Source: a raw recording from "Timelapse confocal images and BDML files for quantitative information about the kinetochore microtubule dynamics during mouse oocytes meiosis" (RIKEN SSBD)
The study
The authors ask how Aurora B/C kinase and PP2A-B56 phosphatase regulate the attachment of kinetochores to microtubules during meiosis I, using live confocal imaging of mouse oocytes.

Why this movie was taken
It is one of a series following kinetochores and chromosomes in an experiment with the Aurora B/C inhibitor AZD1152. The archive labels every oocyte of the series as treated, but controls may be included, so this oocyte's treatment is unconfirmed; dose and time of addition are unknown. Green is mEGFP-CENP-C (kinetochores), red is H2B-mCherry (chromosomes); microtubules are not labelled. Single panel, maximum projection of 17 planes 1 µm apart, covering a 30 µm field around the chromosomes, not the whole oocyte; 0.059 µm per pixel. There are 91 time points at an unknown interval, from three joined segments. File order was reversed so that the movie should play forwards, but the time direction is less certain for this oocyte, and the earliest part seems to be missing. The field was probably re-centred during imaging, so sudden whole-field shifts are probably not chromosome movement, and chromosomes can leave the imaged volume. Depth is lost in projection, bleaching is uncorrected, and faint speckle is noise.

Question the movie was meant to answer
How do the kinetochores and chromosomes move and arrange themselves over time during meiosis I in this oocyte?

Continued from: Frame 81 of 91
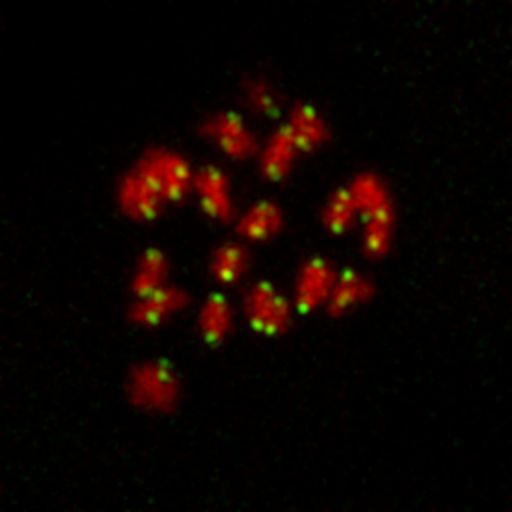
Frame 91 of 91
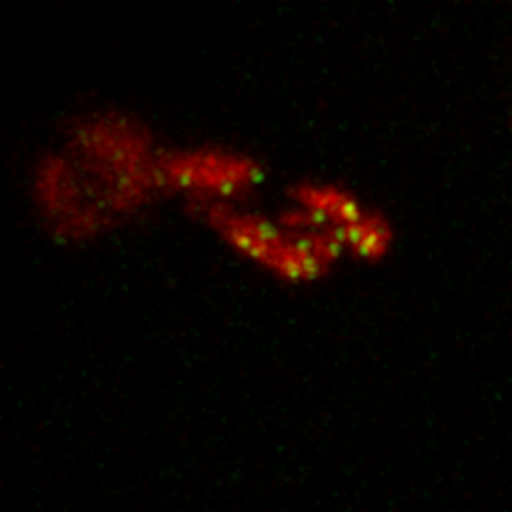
Homologous chromosomes now separate in anaphase I, without complete congression. The outliers and kinetochore pairs first spread apart again, then within about two time points the band's bivalents are drawn into parallel strands about 7 µm long, with CENP-C toward both poles. Some homologues move out beyond the band kinetochore-first, arms trailing, as expected once cohesion on the arms is cut and kinetochore fibres pull. One outlier still lies toward each pole, about 20–22 µm apart. The line joining them then swings by roughly 50° in one step, so the whole spindle probably rotates. The chromatin divides into two sets, one dim and blurred with few clear kinetochores, probably because it lies deep or near the edge of the imaged volume.

A dense chromatin mass carrying CENP-C still joins the sets at the end, suggesting lagging or unseparated chromosomes. A faint outlier apparently joins the dim set; if both its homologues go there, it would mis-segregate. Aurora B/C inhibition could explain this by weakening correction and checkpoint control, but mouse meiosis I is known to proceed despite a few misaligned bivalents (PMC3898714), so treatment is not established. Separation supports the assumed time direction. Polar-body extrusion cannot be judged.

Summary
In meiosis I, each bivalent must turn its two homologues' kinetochores toward opposite spindle poles before the homologues part. Aurora B/C loosens wrong attachments and PP2A-B56 stabilises attachments. Frame numbers serve as times because the interval is unknown. At frame 1, clustered bivalents surrounded a chromosome-poor centre, probably the unlabelled spindle. By frames 2–15 they had spread into a prometaphase belt, with many kinetochores facing inward and some small bivalents already looking bi-oriented. Bivalents kept changing neighbours, probably by kinetochores gliding along microtubules. Between about frames 23 and 29 most CENP-C pairs came to share one axis, implying a bipolar spindle, and by frame 37 a loose equatorial band had formed with outliers beyond it. Between frames 38 and 69 the spindle probably turned and tilted, so the band appeared as an open ring (frames 51–57). One bivalent that had lain level with the band probably moved poleward by frame 69. It and one long-polar bivalent then probably joined the band during frames 69–81, leaving one outlier toward each pole. Anaphase I began around frames 84–85, when bivalents were drawn into strands about 7 µm long; by frame 91 the chromatin had divided into two sets that were still connected.

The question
The movie answers this partly. Bivalents go from clusters (frame 1) to a belt (frames 6–22), then to a shared axis and loose band (frames 23–38), an open equatorial ring (frames 51–57) and separation (frames 84–91). Most come to look bi-oriented, with kinetochores about 2–4 µm apart, but no tight plate forms, and several outliers keep both kinetochores facing the band (frames 37–81). By contrast, two of three other oocytes in the series form a compact plate, and in all three the chromosome sets part within a few time points; their treatments are unconfirmed too. Unlabelled microtubules leave attachments inferred, projection confuses tilt with tension, and crowding obscures late anaphase. Homologues parting at the end support the assumed time direction, but treatment and interval are unknown, so the movie cannot show what Aurora B/C inhibition does.

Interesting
1. Polar bivalents apparently sit near the poles with kinetochores facing the band for much of the movie, yet one probably crosses about 7 µm to the band late (frames 73–76), and another leaves the band's level and returns (about frames 47–75). Attachments may still be exchanged late, or motors may carry the bivalents along microtubules. In cultured human somatic cells, Aurora kinases hold polar chromosomes back, and most can start congressing once Aurora B is inhibited (PMC12540835); whether oocytes share this is unknown. Confidence is moderate for the movement, low for the cause. Test: label microtubules and poles, track in 3D, and inhibit CENP-E with and without AZD1152.

2. Bi-oriented-looking bivalents slide several micrometres among neighbours while keeping their orientation (frames 23–28, 53–57). Kinetochores may hold lateral contacts, which predominate in mouse oocytes while the spindle becomes bipolar (PMC7253481), or whole microtubule bundles may move. Confidence is moderate. Test: photoactivate tubulin beside tracked kinetochores, and check for cold-stable end-on fibres.

3. Anaphase begins with bivalents still polar, and a CENP-C-bearing mass still joins the two sets six time points after the strands appear (frames 85–91). The meiosis I checkpoint is known to tolerate a few misaligned bivalents (PMC3898714), and uncorrected attachments may then cause lagging chromosomes. Confidence is moderate for early anaphase, low to moderate for lagging, since overlap could mimic it. Test: image Mad2 and securin, then count chromosomes in egg and polar body, comparing confirmed controls with AZD1152-treated oocytes.

